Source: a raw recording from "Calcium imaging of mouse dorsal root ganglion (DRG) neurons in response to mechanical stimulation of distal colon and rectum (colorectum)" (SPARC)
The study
Colorectum, spinal nerves and attached DRGs were removed together and kept in warm Krebs solution. The collection was made to characterise how colorectal sensory neurons respond to mechanical stimuli (distension, mucosal shear) and then to chemical ones, and to map where these neurons lie in the thoracolumbar and lumbosacral ganglia.

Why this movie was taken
It is one recording of many, not selected for its content. It shows the L6 DRG of mouse 20200123 (female, 16.7 weeks, saline group), live ex vivo and still connected to the colorectum. VGLUT2 sensory neurons express GCaMP6f, which brightens when calcium rises. The stimulus, read from the file name, is fluid flow along the colorectal lining; onset times are not recorded. Only a small share of the ganglion's neurons serve the colon. Top: widefield fluorescence, reduced in size. Bottom: same field, aligned, showing each spot's rise over its baseline relative to its surroundings (black none, white 5%), lightly smoothed. This hides field-wide changes, and focus shifts, movement or debris can also light it up; rings or crescents during shifts are probably dust. 175 frames, 0 to 34.8 s, one kept in 12 of 2100, so brief events may be missed. Scale not recorded.

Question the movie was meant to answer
Do any neurons in this ganglion change calcium during mucosal shear, and if so which, when and where?

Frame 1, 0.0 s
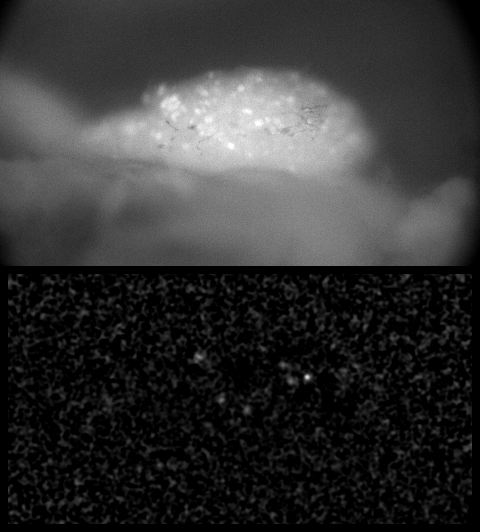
The L6 ganglion holds the cell bodies of sensory neurons, each with a single axon that splits toward the periphery and the spinal cord. In the mouse, L6 afferents reach the distal colorectum mainly through the pelvic nerve. When flow drags on the mucosa, their endings can open mechanically gated channels and fire. Spikes that invade the soma open voltage-gated calcium channels, and GCaMP6f reports the calcium. In DRG somata of this kind of preparation a single spike usually adds more than 3%, and the signal takes 1 to 2 s to return to baseline (PMC6513768). The soma thus gives a delayed, summed readout of events in the gut wall, and only the few colonic neurons should answer shear.

At this point most neurons sit near their resting calcium. The many bright somata in the widefield view differ in steady brightness, which probably reflects indicator level, resting calcium and depth, not firing. About half a dozen small spots already exceed baseline: one compact and strong, the others faint. The strongest lies among the dark branching strands on the ganglion surface, probably capillaries or pigment cells, so slight movement of a strand could mimic it. Otherwise these may be neurons with ongoing activity or calcium still falling from earlier firing. With stimulus onset unknown, none can yet be tied to shear.

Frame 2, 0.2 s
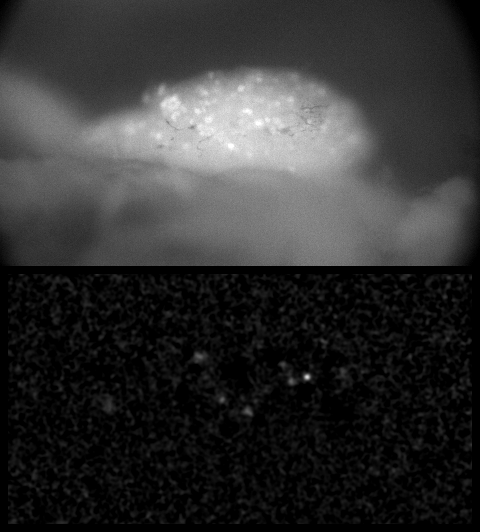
The ganglion did not visibly change its activity over this 0.2 s. The same few spots remain above baseline in the same places, including the strong one among the dark surface strands, and no further soma clearly joins them. A faint, diffuse patch toward the tapering end of the ganglion stands out slightly better, but mainly because the background grain is weaker, so it is not evidence of a new response.

Their persistence makes random camera noise an unlikely source of the brighter spots. It does not settle whether they are neurons, because GCaMP6f in DRG somata takes 1 to 2 s to lose its signal (PMC6513768): calcium left from earlier spikes, continued firing and a small fixed displacement of the tissue would all look alike over so short a time. A decline over the next second or two would favour calcium being cleared from the somata, whereas a steady signal would point to ongoing firing or displacement.

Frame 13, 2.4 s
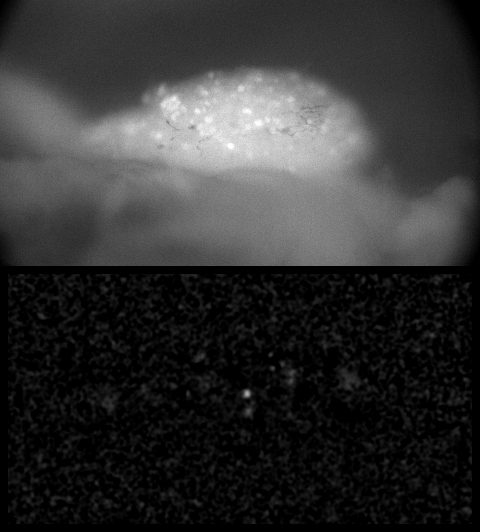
The ganglion shows different time courses at different spots, as expected if individual neurons load and clear calcium separately. The strong spot among the surface strands weakens markedly by 0.6 s and is gone by 2.4 s, which fits GCaMP6f clearing over 1 to 2 s after a brief burst. The pair beside it brightens within about 0.4 s, peaks near 0.8 s and loses half its signal in the next second or so. That quick rise and slower fall also fit a short burst, followed by a faint remainder that could be weak firing or uneven background.

A new compact spot in the middle of the ganglion is faint at 2.0 s and the strongest by 2.4 s. It is the best candidate so far for a soma taking in calcium through voltage-gated channels as spikes arrive. The ganglion as a whole stays still during this rise, and neither the lower somata nor the surface strands change measurably in sharpness, so displacement is a poor explanation for it. The broad, faint patch at the rounded end is larger than a soma in focus and remains unexplained. Whether the new spot decays in place will test the neuronal reading; no link to shear can be made yet.

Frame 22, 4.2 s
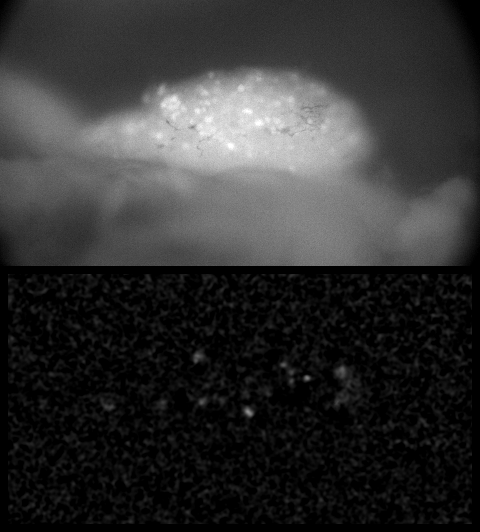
The neurons now look active one after another rather than together. The central candidate soma fades in place from 2.4 s and is gone by 3.6 s, as expected if calcium is pumped out after a short burst; this strengthens the neuronal reading. As it fades, an upper soma toward the rounded end gives a brief rise that peaks near 2.8 s, and two neighbours toward the tapering end follow, one peaking near 3.2 s and the other near 3.6 s. A soma just below the central one, weakly bright since the start, then climbs and stays bright at 4.2 s.

The spot among the surface strands that was strong at the start lights again in the same place at 3.6 s. It rises by about 5% within 0.4 s, so it probably marks a neuron firing a second burst.

The ganglion holds still until about 4.0 s, so movement does not explain these separate rises. Only as the interval ends does the tissue begin to shift, and broad patches at the rounded end strengthen with it. The firing before that shift could be spontaneous, or shear reaching different endings at different times; no onset is recorded.

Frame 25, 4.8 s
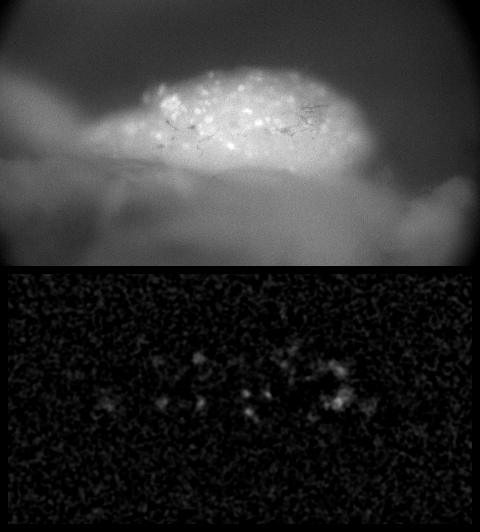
The ganglion is abruptly displaced, and this movement explains the broad changes better than a wave of firing does. The whole ganglion shifts slightly within about 0.4 s around 4.2 s and stays shifted; the rounded end brightens and two broad patches flanking the dark strands strengthen. Calcium entering one soma should give a compact spot, not irregular patches bordering a strand network.

This jolt may mark flow starting in the gut. In distension recordings of this same ganglion, it is displaced in four steps of about five seconds, the pattern of the pressure protocol in such preparations (PMC6513768), and a second shear recording shows a similar jolt at the same moment. The onset remains an inference, because gut and ganglion are coupled only through nerve and tissue.

Some neurons are probably firing too. The soma below the central one dims but stays above baseline, as calcium clearance would predict. The central candidate soma lights again at 4.4 s, in the same place as its first burst, and a compact neighbour toward the rounded end appears with it. Both coincide with the jolt, so either shear or displacement could be involved. The spot among the strands fades by 4.8 s. Firing by the central soma before the jolt shows that it can also be active without it.

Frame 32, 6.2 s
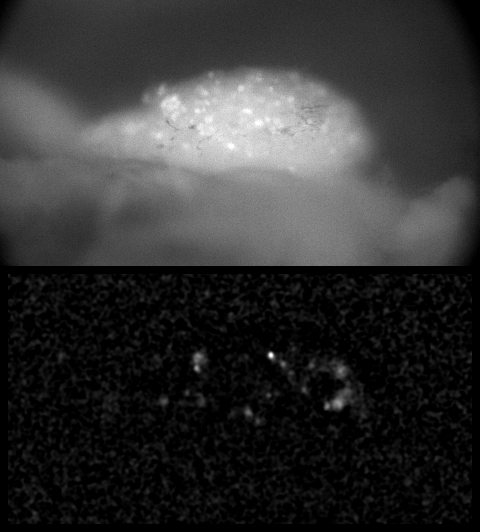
One soma near the upper edge, midway along the ganglion, is now the strongest candidate for a neuron answering shear. It is faint at 4.8 to 5.0 s, climbs over about a second and stays high to 6.2 s, and it coincides with a small, round cell body in the widefield view. A single spike should raise GCaMP6f faster and then let it fall, so this slow climb would need a train of spikes whose calcium summates. A smaller spot at the lower border of the bright soma cluster also rises from about 5.2 s.

The surface strands sharpen when the ganglion jolts, so focus must be considered. However, the sideways displacement is finished by about 4.6 s while the upper-edge soma keeps climbing, to about 8 to 9% above its local baseline, and bright steady somata change by about 1% or less. Lateral movement alone could not produce that rise, although a local change in depth could contribute. If the jolt marks flow onset, both cells begin about half a second to a second after it.

The patches at the rounded end form a broken ring around the strand network, which fits displacement rather than neurons. Meanwhile, the central soma's second signal is lost by 5.6 s and its neighbour nearly so by 6.2 s, compatible with calcium clearance. Decay of the new signals while the somata stay in place would favour firing.

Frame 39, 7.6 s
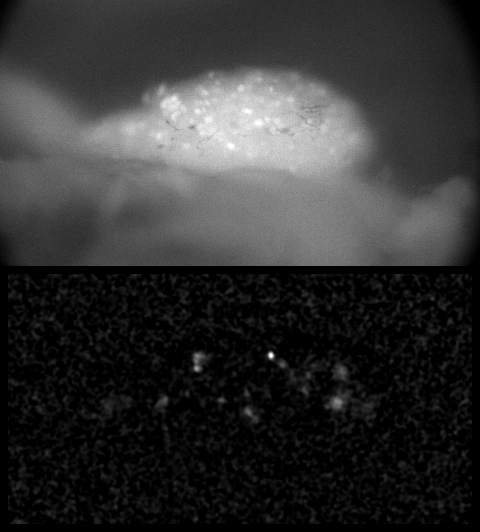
The upper-edge soma holds its calcium signal above baseline throughout this 1.4 s, with no decay yet. If this is a neuron, it is probably still firing, with new calcium entry balancing clearance, as a slowly adapting or spontaneously active afferent might do. A small soma that moved into focus and stayed there would also look steady, and in the widefield view it remains distinct.

The soma at the lower border of the bright cluster climbs and dips, with a peak near 6.6 s, as successive bursts would make it do. The central soma lights again faintly, peaking near 7.2 s in the place of its two earlier signals, so it probably fires a third, weaker burst; a small neighbour toward the tapering end follows by 7.6 s. A soma between the centre and the strand network also gives a brief, small rise at 6.2 s. These cells do not rise together.

The rounded end behaves differently: its broken ring thins and its upper patch weakens, while a diffuse haze spreads from the lower patch toward the margin. A faint broad patch also strengthens at the tapering end. The ganglion is slowly settling back from its jolt, which explains these broad changes better than neurons do. The upper-edge signal does not follow the ring's decline, which modestly favours firing.

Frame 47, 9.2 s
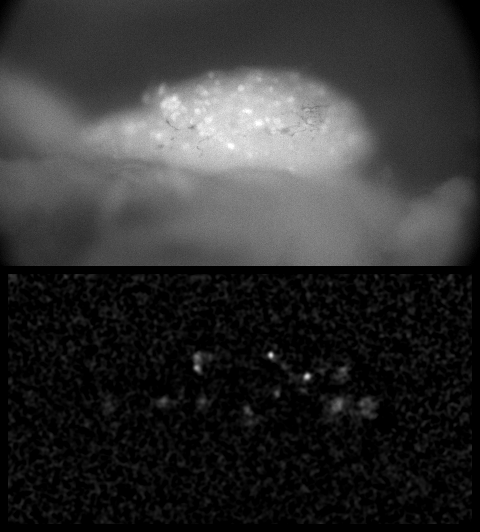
One neuron at the edge of the strand network probably fires a new burst late in this interval, its third, because the compact spot lies where spots stood at the start and at 3.6 s. It is absent at 8.6 s, clear by 9.0 s and strong at 9.2 s, a rise of several percent within about 0.4 s, as a spike train loading one soma with calcium would give. The ganglion makes no sudden movement then, only continuing to settle slowly, so a strand sliding off a bright cell is a poor explanation. Decay over the next second or two would favour firing.

A soma between the centre and the strand network brightens at the same moment, as it did briefly at 6.2 s, so it may be firing single spikes or short bursts. The soma at the lower border of the bright cluster peaks again near 8.0 s, dips and begins to recover. A small spot below the cluster rises and fades between 8.2 and 9.2 s, more like a brief burst.

The upper-edge soma dims by about 8.2 s, then holds a slightly lower level, as if its firing rate had dropped. At the rounded end, haze condenses into a broad patch near the margin, which supports continuing tissue movement. If the jolt at 4.2 s was flow onset, these bursts fall within flow, but spontaneous firing would look the same.

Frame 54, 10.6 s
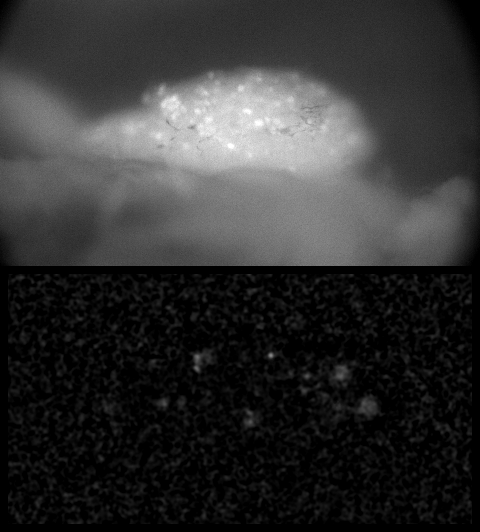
The neuron at the edge of the strand network has probably stopped firing and is clearing its calcium. Its signal falls steadily from 9.4 s and leaves only a faint trace by 10.6 s. A fast rise followed by about 1.4 s of decay matches the 1 to 2 s that GCaMP6f needs to recover in DRG somata (PMC6513768), so this is a good case of a brief spike train. The soma between the centre and the strands fades by about the same time.

At the rounded end, the broad patch just above the strands strengthens and the one below nearly vanishes. These patches are several times wider than a soma in focus and trade brightness together while the ganglion is still settling from its jolt, so tissue movement, or light from blurred deeper cells, explains them better than calcium entry.

The upper-edge soma holds until about 10.0 s, then loses part of its signal by 10.6 s. Slower firing would do this, and upper-edge cell bodies do not lose measurable sharpness at the time, so a focus change is less likely. The soma at the lower border of the bright cluster peaks near 9.4 s and weakens. Shear remains possible but unproven as the cause.

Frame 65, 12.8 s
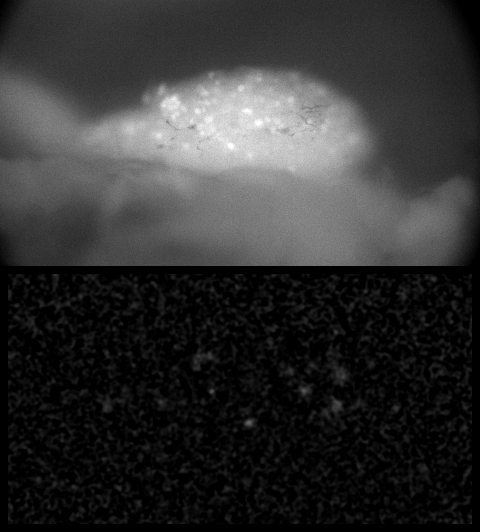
The upper-edge soma, if it is a neuron, has probably stopped sustained firing and cleared its calcium. Its signal partly recovers by 11.0 s, stays visible through 11.6 s, weakens at 12.0 s and is nearly lost by 12.4 s. The drop I noted at 10.6 s was therefore not its final decay. Its long signal lasted about seven seconds and waned while the ganglion settled back, so an adapting afferent and a cell slowly leaving focus both remain possible; the partial recoveries favour firing.

The soma between the centre and the strand network gives its third brief rise, appearing within about 0.4 s at 11.4 to 11.6 s and gone by 12.4 s. Its rises at 6.2, 9.0 and 11.4 s are spaced by two to three seconds, as a slowly and fairly regularly firing neuron would give.

A small soma toward the tapering end from the centre lights near 11.8 s and again at 12.8 s, also like brief bursts. A spot nearer the strands holds a faint, slowly varying signal, more like drift, and at the rounded end the margin patch fades as the patch below the strands strengthens. A lower central spot peaks near 11.5 s and persists. The cells share no single onset here.

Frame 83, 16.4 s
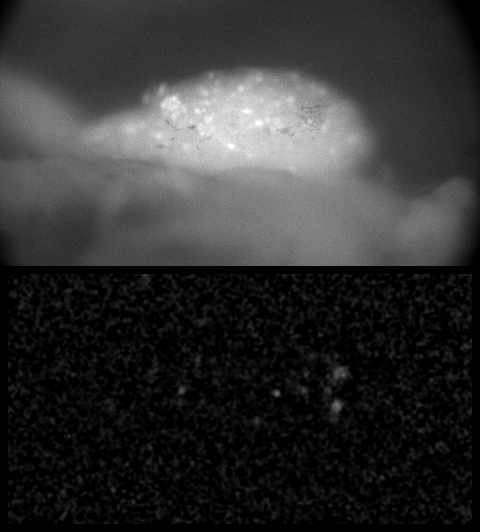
The neuron between the ganglion's centre and the strand network keeps firing in repeated brief bursts or single spikes, and they now come closer together. Its compact spot returns in the same place at 13.6 to 14.0 s, is absent at 14.6 and 15.2 s, then reappears between 15.4 and 15.8 s and persists to 16.4 s. Each rise takes about 0.4 s and the fall about a second, as GCaMP6f would report spikes separated long enough for calcium to clear. The ganglion hardly moves over this interval, so recurring displacement is a poor explanation. Whether the firing follows flow or is an intrinsic rhythm is unknown.

Elsewhere, activity stays scattered. The upper-edge soma brightens again, faint at 14.0 s, stronger at 14.6 s and gone by 15.2 s, as a short burst would be, and starts another rise at 16.4 s. The small soma toward the tapering end from the centre fires again near 14.2 s. Near the bright soma cluster, one spot disappears after 14.6 s while a close neighbour lasts to 15.8 s; separate cells could explain this.

The lower central soma fades from 12.8 s over about two seconds, within the range for GCaMP6f clearance. A compact spot beside the strands starts to flicker from about 15.4 s, close to broad patches that still look unlike single cells. No shared response to shear emerges.

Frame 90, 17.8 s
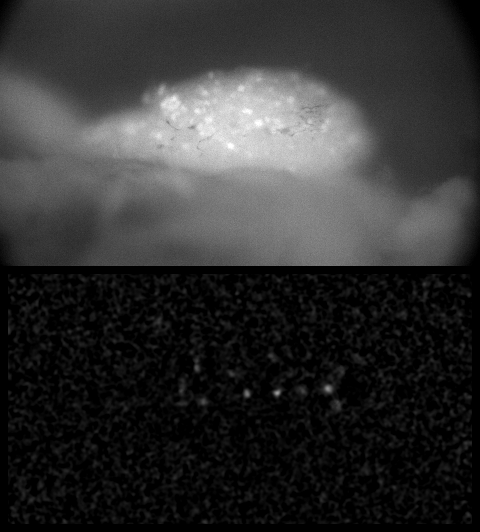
Several neurons rise within about a second of one another, which could mean that a common input is driving a few of them or that independent bursts coincide. Tissue movement is now an unlikely cause, because the ganglion holds still and neither somata nor strands change measurably in sharpness. The soma between the centre and the strand network stays bright and steps up again at about 17.2 s, as repeated spikes whose calcium summates would make it do.

The central soma, which fired short bursts earlier, begins a new rise: it is first visible at 17.4 s and strong by 17.8 s. A neighbour of it toward the upper edge and tapering end also lifts faintly above baseline from about 16.8 s.

A compact spot beside the strands grows from 16.8 s to 17.8 s with dips between, more like a firing soma than a focus change, while the broad patches above and below it fade. The upper-edge soma appears by 17.4 s and weakens by 17.8 s, perhaps another short burst, and the soma at the lower border of the bright cluster lifts as well. The clustering is suggestive, but the cells begin at different moments, so it does not establish a shear response.

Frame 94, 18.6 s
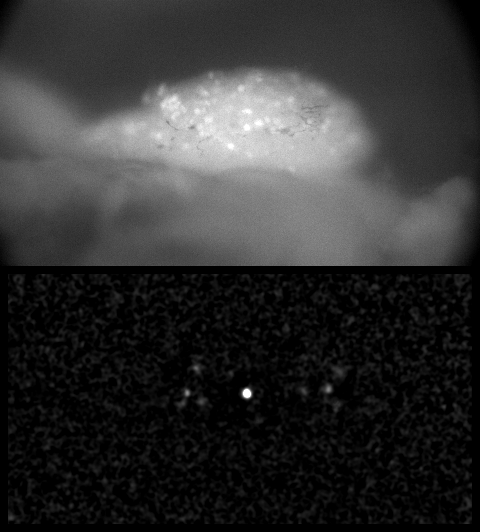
One neuron at the ganglion's centre is now almost certainly firing a sustained train of spikes, the clearest response so far. It is the soma that gave short bursts near 2.6, 4.6 and 7.2 s. Its signal climbs from 17.8 s, reaches the display ceiling by about 18.2 s and marks a full, round soma at 18.6 s, when its fluorescence is more than 10% above its local baseline. A rise lasting most of a second is slower than GCaMP6f's response to one spike, so calcium is probably entering with each spike faster than the cell clears it. The same cell body, inconspicuous at rest, now stands out in the widefield view while its close neighbours keep their sharpness and brightness, so focus or movement is a poor explanation.

The soma between it and the strands fades over the same interval and is lost by 18.4 s, so the clustered rises at 17.8 s now look less like shared drive. A small soma near the bright cluster rises within about 0.4 s at 18.2 s, probably a separate brief burst, and the spot beside the strands stays bright. A dominant responder suits sparse colonic innervation, but this neuron also fired before the jolt at 4.2 s that may mark flow onset, and its main train starts about 13 s after it. Spontaneous firing is therefore a strong alternative.

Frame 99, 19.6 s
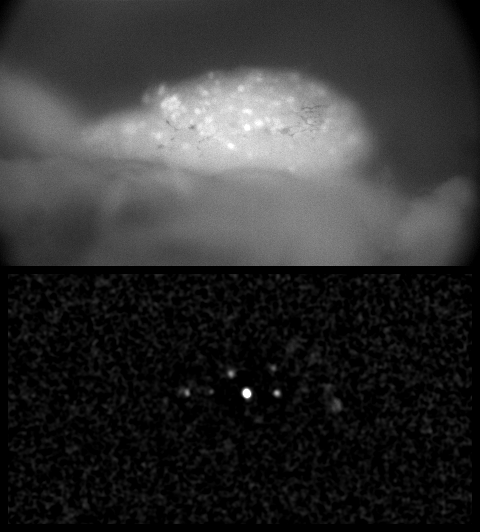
The central neuron probably keeps firing, because its calcium signal holds for the whole second. The bottom view is at its display ceiling, but the widefield fluorescence of the soma itself also stays level, roughly 12% above its local baseline from 18.6 s on. GCaMP6f in DRG somata begins to fall soon after spiking stops, so a flat plateau of this length points to continued calcium entry. The ganglion does not move or lose sharpness measurably meanwhile, so the response is not following focus.

Three weaker somata around it are probably active too. The one toward the upper edge and tapering end, faintly raised before, strengthens from 18.8 s. An upper one toward the rounded end, which gave a brief burst near 2.8 s, steps up at 19.0 s. The one toward the strands, already seen in repeated bursts, rises sharply at 19.4 s, by about 5% within 0.4 s. A small soma near the bright cluster dims and rises again by 19.4 s. Such quick, separate rises in still tissue suit spikes in individual neurons. Flow could recruit them in turn, but independent spontaneous firing would look the same.

The spot beside the strands fades as the broad patch below it strengthens; its earlier dips and rises suggest a firing soma, whereas the patch is too broad to be one cell in focus.

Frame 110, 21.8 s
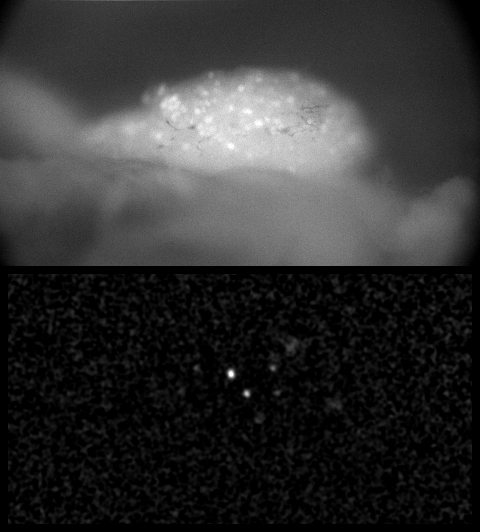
The central neuron is probably slowing or ending its spike train and clearing a large calcium load. Its fluorescence begins to fall at about 20.2 s and its signal shrinks from the display ceiling, which the centre of the soma leaves only after about 21.0 s, to a modest level by 21.8 s. Its soma then no longer stands out in the widefield view although neighbouring cell bodies stay distinct. That fall in place completes a rise, plateau and decay, strengthening the case for firing over focus.

As it declines, the neighbour toward the tapering end and upper edge steps up between 20.4 and 21.0 s, then stays strong to 21.8 s. A small soma becomes distinct there, making this spot a likely second firing neuron. Flow reaching separate endings in turn could produce the staggered timing, but so could independent spontaneous firing.

The soma toward the strands clears, then rises again within about 0.4 s at 21.0 s, continuing its series of brief bursts. The upper-edge soma and the upper neuron toward the rounded end both step up at about 20.2 s. The tissue stays still, so these are more likely short bursts than slight movement. A broad patch beside them strengthens and is not explained by a single soma.

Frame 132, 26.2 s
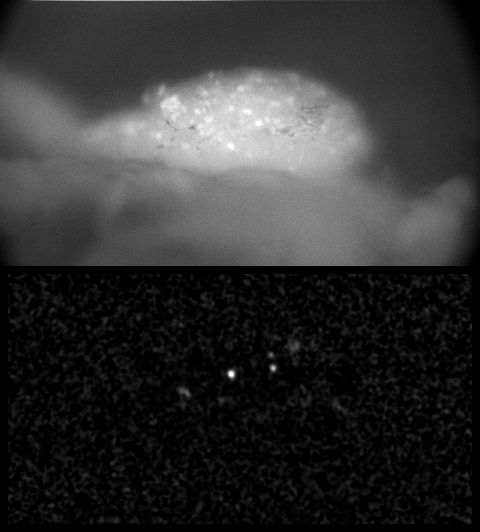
The likely second neuron, toward the upper edge and tapering end from the central one, probably keeps firing. Its signal stays near the display ceiling throughout, making over five seconds of strong signal, far longer than GCaMP6f would need to decay after a short burst. Its soma remains distinct, so a small cell held in focus is still possible, but its steadiness while nearby spots change favours sustained firing. A slowly adapting afferent under continued shear or a spontaneously active cell could do this.

The central neuron nearly completes its recovery: it falls to a faint trace by 23.2 s and into background over the next three seconds, as expected once spiking stops and calcium is cleared.

The upper neuron toward the rounded end fires a slower train: its spot builds in steps from 21.8 s, peaks near 24.8 s, then partly declines. The soma below it rises and falls repeatedly, strongest near 23.0 s, and is lost by 25.4 s. A small soma near the bright cluster jumps by about 4% at 23.2 s and stays raised, while the ganglion is still, so it is more likely firing than movement. The upper-edge soma fires again from 25.0 s, and a small spot between the two strong neurons gives one brief rise near 24.4 s. From about 25.5 s the ganglion starts to shift slightly, opposite to its earlier jolt. Flow could be easing, though this is only a guess.

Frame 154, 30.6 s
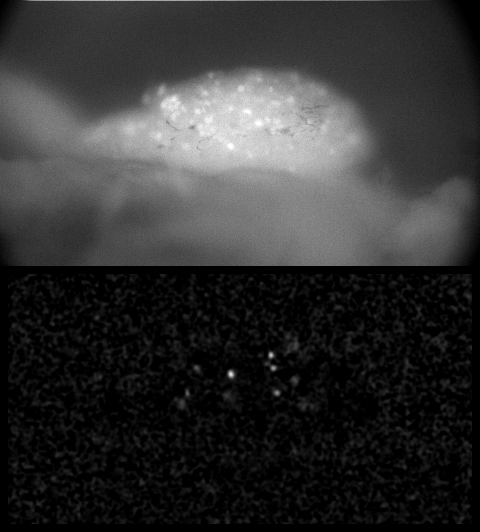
The upper neuron toward the rounded end probably fires another, stronger spike train. Its signal dips to a faint trace at 27.0 s, climbs to the display ceiling by about 28.4 s, holds there to about 29.4 s, then falls to a weak spot by 30.6 s. A compact rise, plateau and fall in one place suits calcium summating over repeated spikes and then being cleared. The likely second neuron stays near the ceiling throughout the other's burst, so the two cells are not driven in step. It begins to dim at about 30.0 s, after about nine seconds of strong signal.

As both cells dim, the upper-edge soma just above the bursting neuron brightens by about 6% within 0.4 s at 30.0 s, and the soma toward the strands rises at about the same time. Both have fired repeatedly before, and neither the strands nor the upper somata sharpen, so new short bursts explain this better than a focus shift. The small soma toward the tapering end from the centre also fires near 27.4 and 28.6 s.

The ganglion completes a small shift between about 25.5 and 27 s, opposite to the jolt at 4.2 s. A second shear recording of this ganglion shifts at a similar time, so flow may have stopped here. The two strong neurons continue for seconds afterwards and one of them then intensifies, which argues against flow directly driving them.

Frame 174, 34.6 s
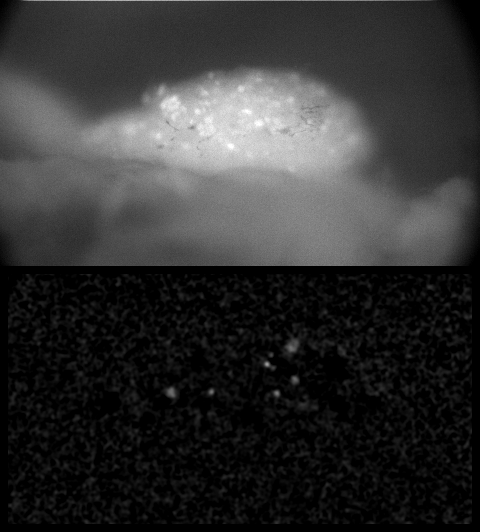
The second neuron has probably stopped firing, but it loses its signal over several seconds, fading from about 30 s with a pause near 32 s to a faint trace at 34.0 s and almost none at 34.6 s. That is slower than GCaMP6f clearance after one burst, so its spike rate probably tapered first.

The upper neuron toward the rounded end brightens again, peaking at about 31.6 s and declining over about two seconds, as another spike train might. The upper-edge soma above it stays bright until about 31.8 s, so the two overlap and are separate cells rather than one light passed between them. A neighbour touching the upper neuron appears from about 30.8 s and strengthens late, to become the brightest of the three by 34.6 s.

The soma toward the strands jumps by nearly 4% at 34.2 s, one more of its brief bursts. The lower spot nearer the strands grows gradually instead, and a broader patch by the dark strand near the bright cluster appears at the end. The ganglion is still and sharpness hardly changes, so one refocusing event does not explain all of these.

A few neurons therefore probably changed calcium during the recording, the central one most convincingly. If the jolt at 4.2 s and the opposite shift near 26 s bracket flow, the central and upper neurons fired outside that period too, which favours spontaneous activity in them. The upper-edge soma and the one at the border of the bright cluster, which rose soon after the jolt, remain the better candidates for shear.

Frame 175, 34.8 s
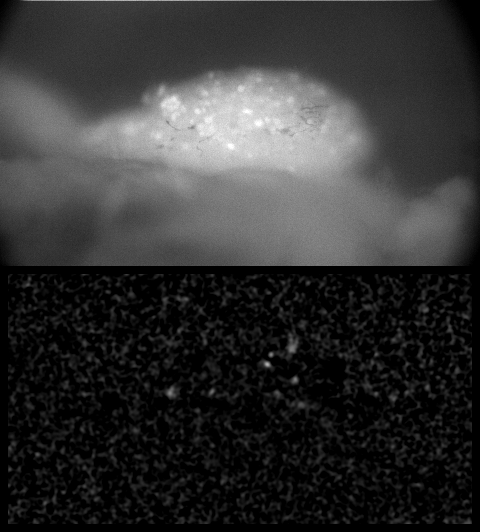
The ganglion shows no convincing new firing in this last 0.2 s. The upper neuron toward the rounded end falls into background, while the neighbour touching it remains the brightest spot in this group. The upper-edge soma just above strengthens. One of the two lower spots near the strands keeps a modest signal while the other, the soma that has fired in brief bursts, drops to a faint trace, as clearance after its last burst would predict. Background grain rises across the whole field here, as it did at the very start of the recording. The two end frames are evidently less averaged in time than the others, so a change seen only now cannot be trusted. The broader patches persist but fade or change shape, which does not look like calcium in single somata.

The recording therefore ends with a few weak signals still above baseline and no shared recovery that would mark the end of a stimulus. The central neuron's earlier rise, plateau and decay remains the best evidence of firing, but nothing here ties it to shear.

